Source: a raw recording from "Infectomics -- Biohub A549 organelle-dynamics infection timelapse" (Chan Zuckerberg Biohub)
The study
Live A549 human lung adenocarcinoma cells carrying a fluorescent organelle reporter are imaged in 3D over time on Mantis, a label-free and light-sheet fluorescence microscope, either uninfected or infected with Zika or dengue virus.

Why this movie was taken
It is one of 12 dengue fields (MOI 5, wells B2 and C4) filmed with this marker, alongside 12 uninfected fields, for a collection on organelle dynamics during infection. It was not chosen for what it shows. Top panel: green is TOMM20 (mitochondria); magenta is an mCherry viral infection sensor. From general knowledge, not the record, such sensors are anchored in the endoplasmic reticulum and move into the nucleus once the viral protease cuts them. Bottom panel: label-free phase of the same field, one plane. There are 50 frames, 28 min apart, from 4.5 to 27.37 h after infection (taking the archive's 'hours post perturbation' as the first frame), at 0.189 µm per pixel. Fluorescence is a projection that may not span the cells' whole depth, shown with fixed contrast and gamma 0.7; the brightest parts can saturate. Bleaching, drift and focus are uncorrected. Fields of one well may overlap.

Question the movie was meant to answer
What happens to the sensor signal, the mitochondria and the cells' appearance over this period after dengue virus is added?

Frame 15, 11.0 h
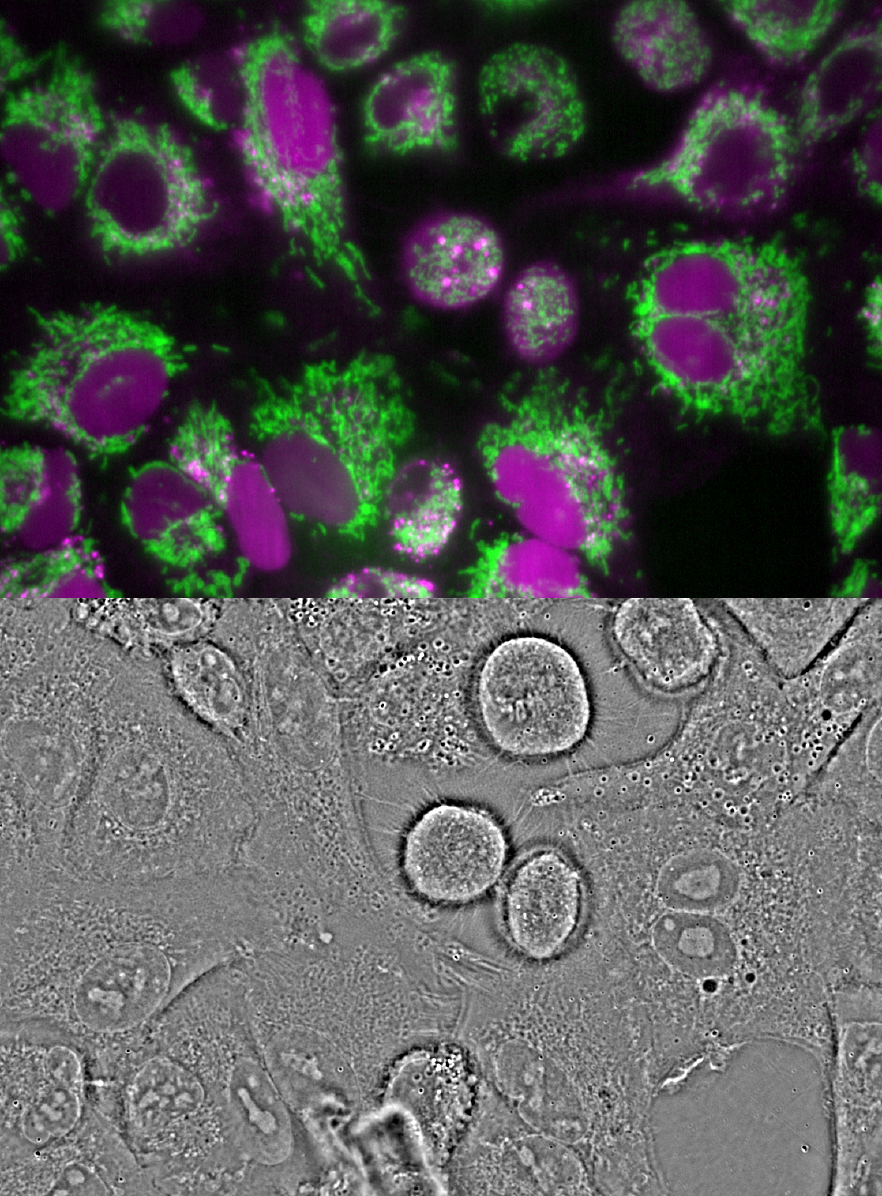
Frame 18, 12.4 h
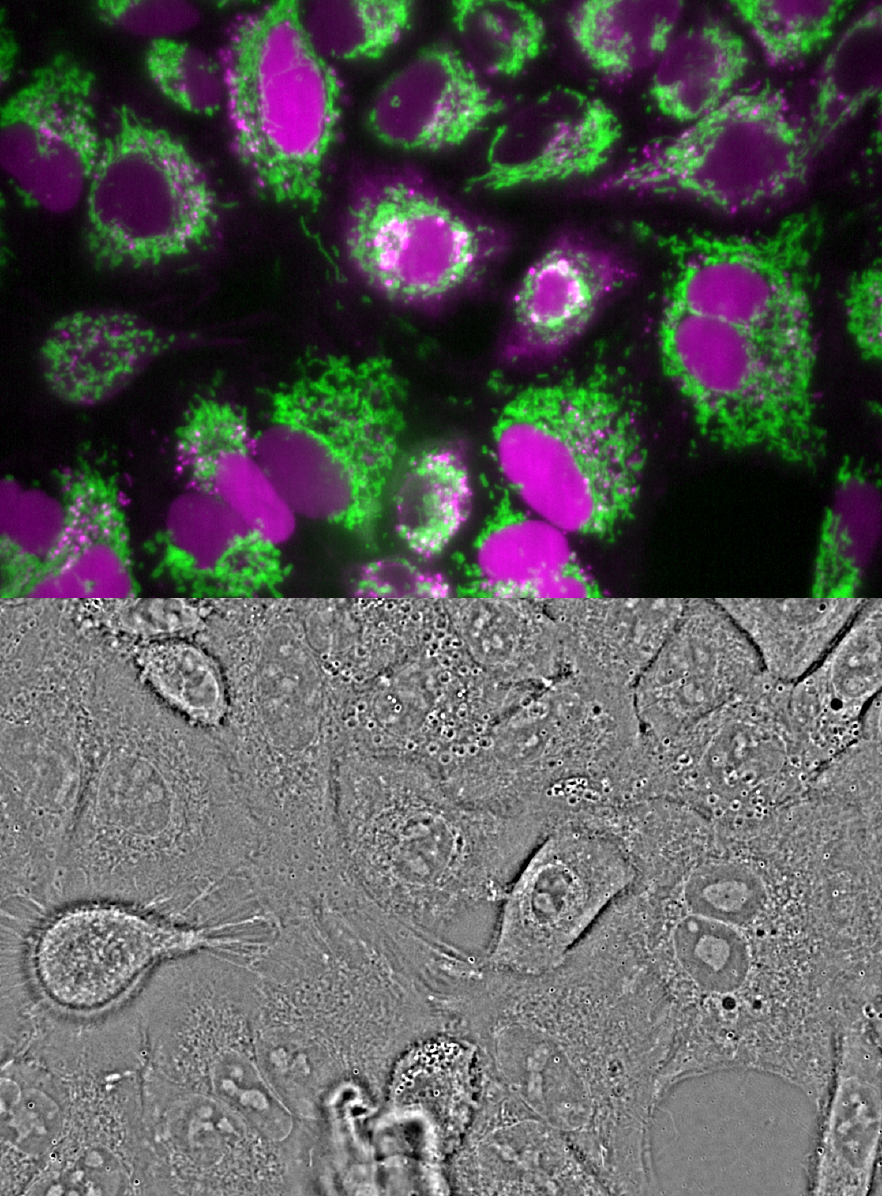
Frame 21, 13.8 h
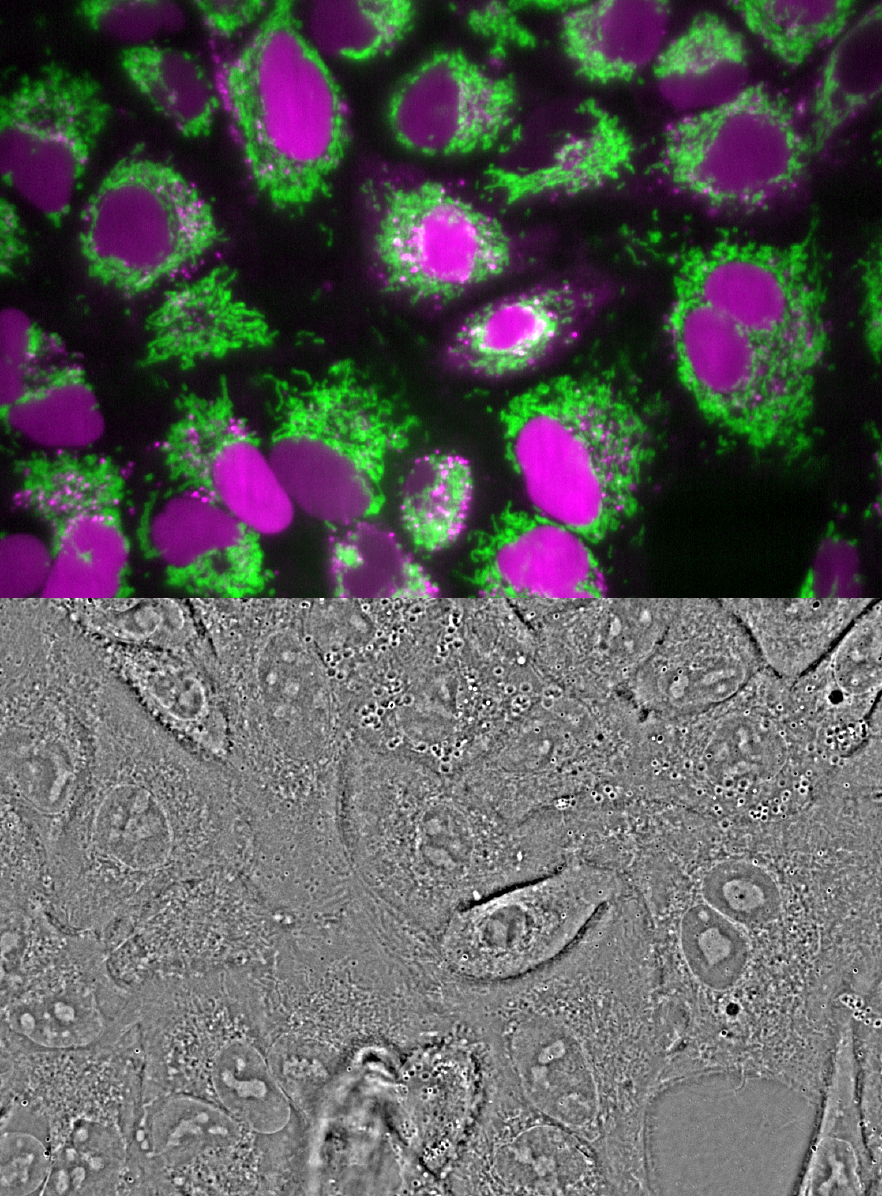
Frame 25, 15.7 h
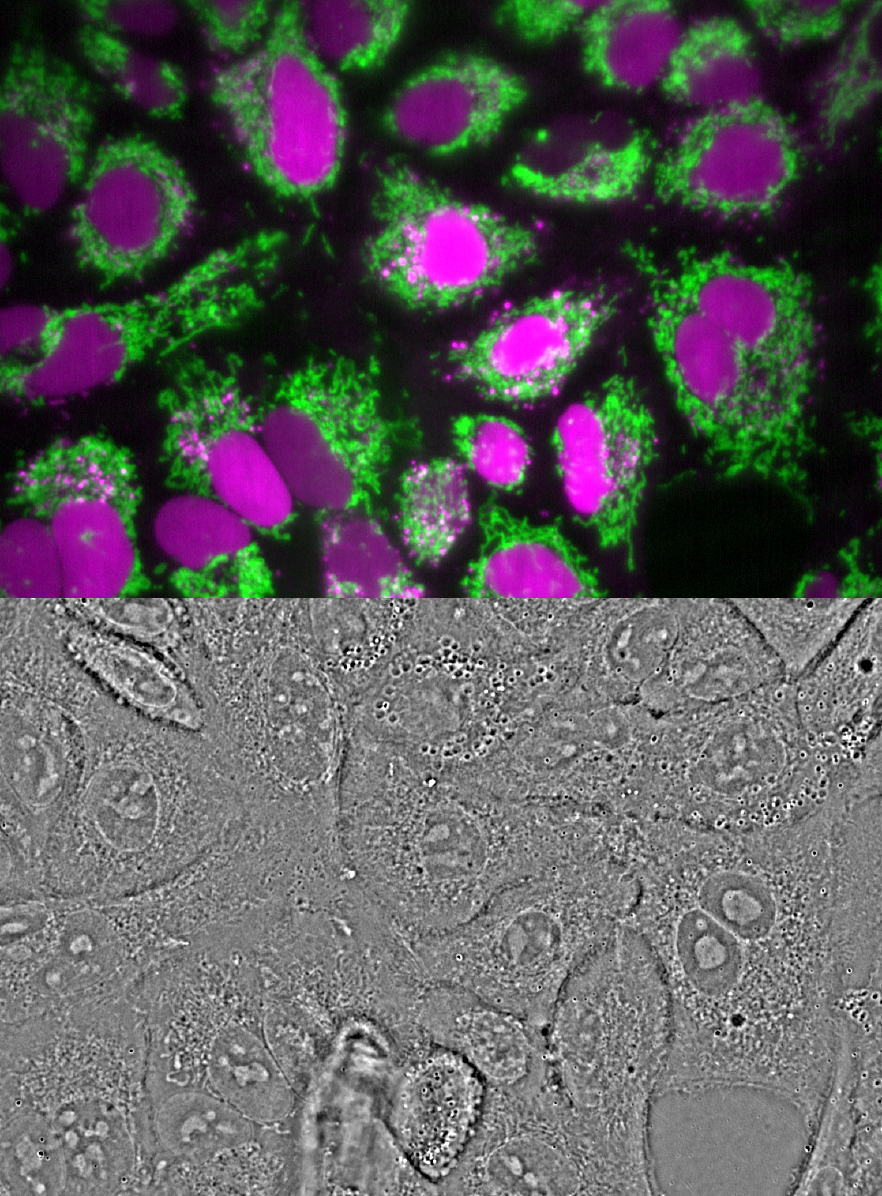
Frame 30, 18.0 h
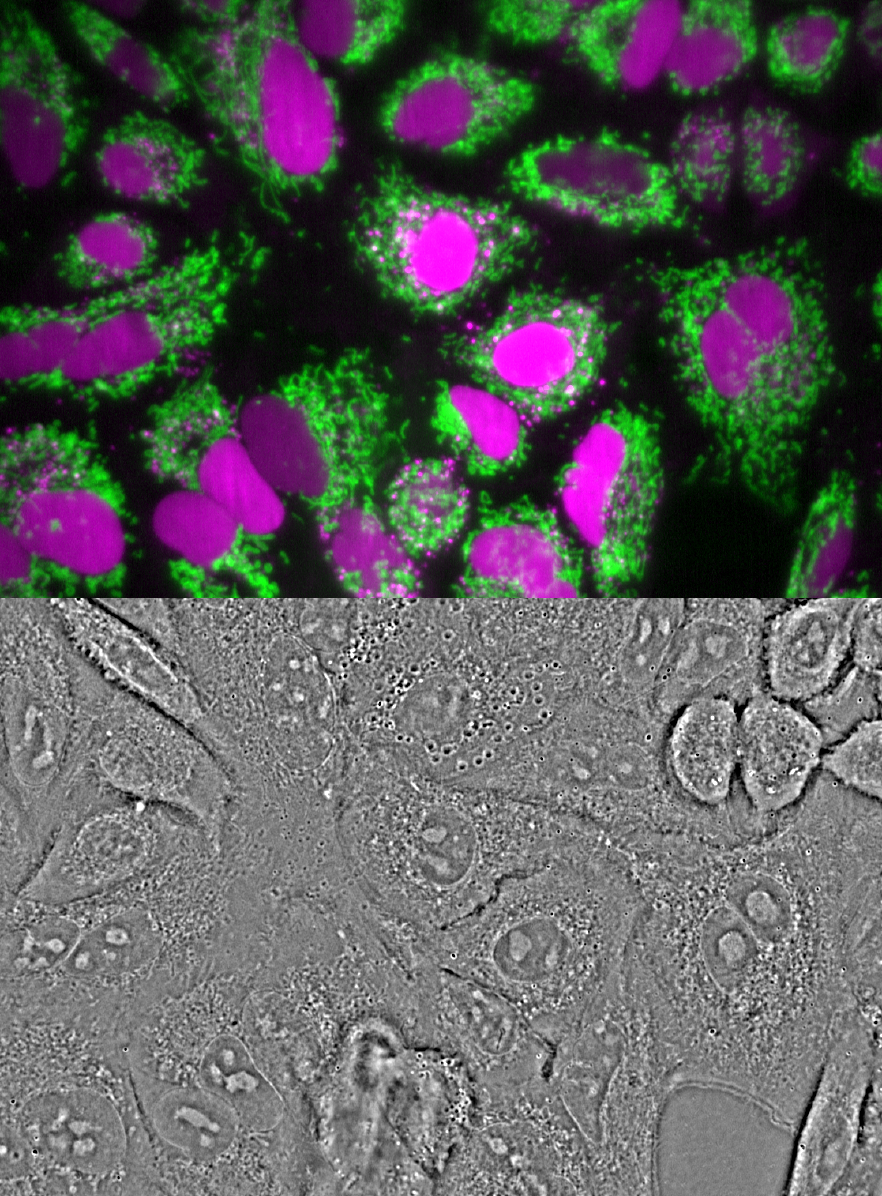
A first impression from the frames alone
Cells with active protease may round up poorly in mitosis. Seen: the sensor-rich and upper cells, still with dark or only partly filled nuclei, round into smooth spheres. Three of the four cells that divide in view with clearly filled nuclei look different. The oval cell trails a one-sided bundle of retraction fibres, then blebs at its poles and respreads raggedly. The gap-side cell floods its cytoplasm with mCherry while still flat and spread. The ring-shaped cell is teardrop-shaped. The upper-right cell is positive but spherical. Known: mitotic rounding needs adhesion disassembly, cortical actomyosin and osmotic swelling. Inference: infection may weaken the coupling between nuclear envelope breakdown and cortical rounding. The sample is tiny, and 28 min sampling may catch cells at different mitotic stages.

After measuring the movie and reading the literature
Odd mitotic shapes also occur without dengue
Three of four infected dividing cells in this movie look flat or teardrop-shaped, but 6 of 14 uninfected divisions did too, and at least 5 of 10 infected divisions across three fields looked smoothly round, so these few cells give no support for weakened rounding, though they cannot rule out a moderate effect.

The deciding test, shape and height matched for mitotic stage with a chromatin or actin marker, cannot be run on these movies. Automated outlining was tried and failed: the known sphere is recovered, but other cells change with threshold. What follows rests on counts by one unblinded reader.

When an adherent cell enters mitosis it dissolves its adhesions, retracts its margins and rounds. The first reader saw that three of four dengue cells dividing with a protease-positive nucleus were not spherical, and asked whether infection uncouples envelope breakdown from rounding.

The shapes are real. The oval cell becomes a teardrop with one-sided fibres, then blebs at both poles. The gap-side cell releases nuclear mCherry while flat and is two cells 28 min later. The ring-shaped cell is a teardrop, then two daughters. The fourth is a sphere.

Uninfected cells show the teardrop and flat shapes too: 6 of 14 divisions were not round in the last frame before daughters, including a teardrop with fibres and three cells still flat or angular without a nuclear outline. Dengue-positive divisions across three fields: 3 of 10, or 5 of 10 if two tailed cells count (p = 0.68 and 1.0). Two positive sister-field cells were flat in one frame and rounded in the next, so flatness can be a passing stage. That the gap-side cell also rounded between frames is inferred.

Results against this reading: the main field is higher than its sisters (3/4 against 0/6, p = 0.033, chosen after looking; p = 0.52 on the strict count). The oval cell is more elongated than most accepted uninfected outlines, and its blebbing has no equally strong control. Power is low: a true 70% dengue rate would be detected only about a quarter of the time. A moderate effect is not excluded.

The oval cell is a lead. Its right-hand part shows no mCherry-positive nucleus above threshold and the left-hand object is larger later, though its area fluctuates and it may merge with neighbours. Failed cytokinesis would fit, and Zika protease cuts Septin-2 and Kinesin-5, but this is one cell at the frame edge.

Phase is one plane and shows the fibres and blebs directly; projection did not make them. It cannot give height, and 28 min sampling can by itself produce the flat class. Incomplete rounding around envelope breakdown is described without virus (PMC5778756).

Conclusion: observation confirmed; interpretation not supported, though not ruled out; cause untested.

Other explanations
1. Dengue infection or protease weakens rounding (about 10%). For: 3 of 4 in the main movie. Against: 0 of 6 (2 of 6 strict) in sister fields, 6 of 14 uninfected. Not excluded: power only 0.26 for a true 70% rate.
2. A subset has an abnormal anaphase cortex and cytokinesis (about 8%). For: 1 cell, the oval one. It blebs at both poles, its right-hand part shows no mCherry-positive object above threshold in frames 20-24, and the left-hand object is 265 um2 at frame 21 and 402 um2 at frame 34, against 245 um2 for the parent nucleus at frame 17. Against: between them the object dips to 183 um2 (frame 23) and at frame 27 splits into two objects (194 and 112 um2); it lies at the frame edge and may merge with neighbours; no chromatin label; binucleate cells also occur uninfected.
3. Pre-existing differences (crowding, gap edge, ploidy): compatible with the leading explanation, not separable here.
4. Display, projection or focus artefact (about 2%). The fluorescence projection may miss depth and the phase is one plane, so height is not measured and a domed cell could look flat. This affects control and dengue movies alike. Teardrop, fibres and blebs appear in raw single-plane phase, so projection, averaging or excerpting did not create them; sparse sampling can create the flat class.

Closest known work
Nearest: PMC5778756 (opened at passages): nuclear envelope permeabilisation and cell rounding at mitotic entry; centrosomal microtubules lengthen while cells 'have yet to complete mitotic rounding'. Same: incompletely rounded cell around envelope breakdown. Differs: HeLa flattened with Rap1*, no virus. Left as new: nothing supported by these movies.
PMC9106588 (opened at passages): focal adhesion disassembly drives rounding and retraction fibres; blocking it prevents rounding. Same: the mechanism supposed. Differs: no virus.
PMC13392929 (opened at passages): review of host proteins cut by dengue and Zika NS3; Septin-2 (failed cytokinesis) and Kinesin-5 (mitotic delay) listed for Zika. Same: viral protease acting on mitosis. Differs: other virus, no rounding phenotype in the passages read.
PMC9640912 (opened; words for mitosis, division, rounding gave no match): ER reporter needing dengue protease cleavage. Same: sensor type. Differs: no mitosis found.
Not opened, abstracts only: PMC9093132, Zika mitotic catastrophe; PMC3874736, bluetongue virus aberrant mitosis; PMC7354628, nucleoporin cleavage.

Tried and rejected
Radial contour finding: rejected, 212 um2 for a sphere given 434-502 um2 later, because centres were misplaced and it locked on internal texture. First local-contrast segmentation: same coordinate error. Repeated with corrected centres and with one absolute threshold series for all fields: the known sphere and B4_000001 frame 12 are recovered, but many cells change aspect ratio with threshold or are not found, so outlines are not used to compare conditions. Earlier wording 'just as often' in uninfected cells was withdrawn: the counts are too few. The oval cell's later fate was followed only by mCherry areas. The uninfected fields come from one well, two of them sparse.

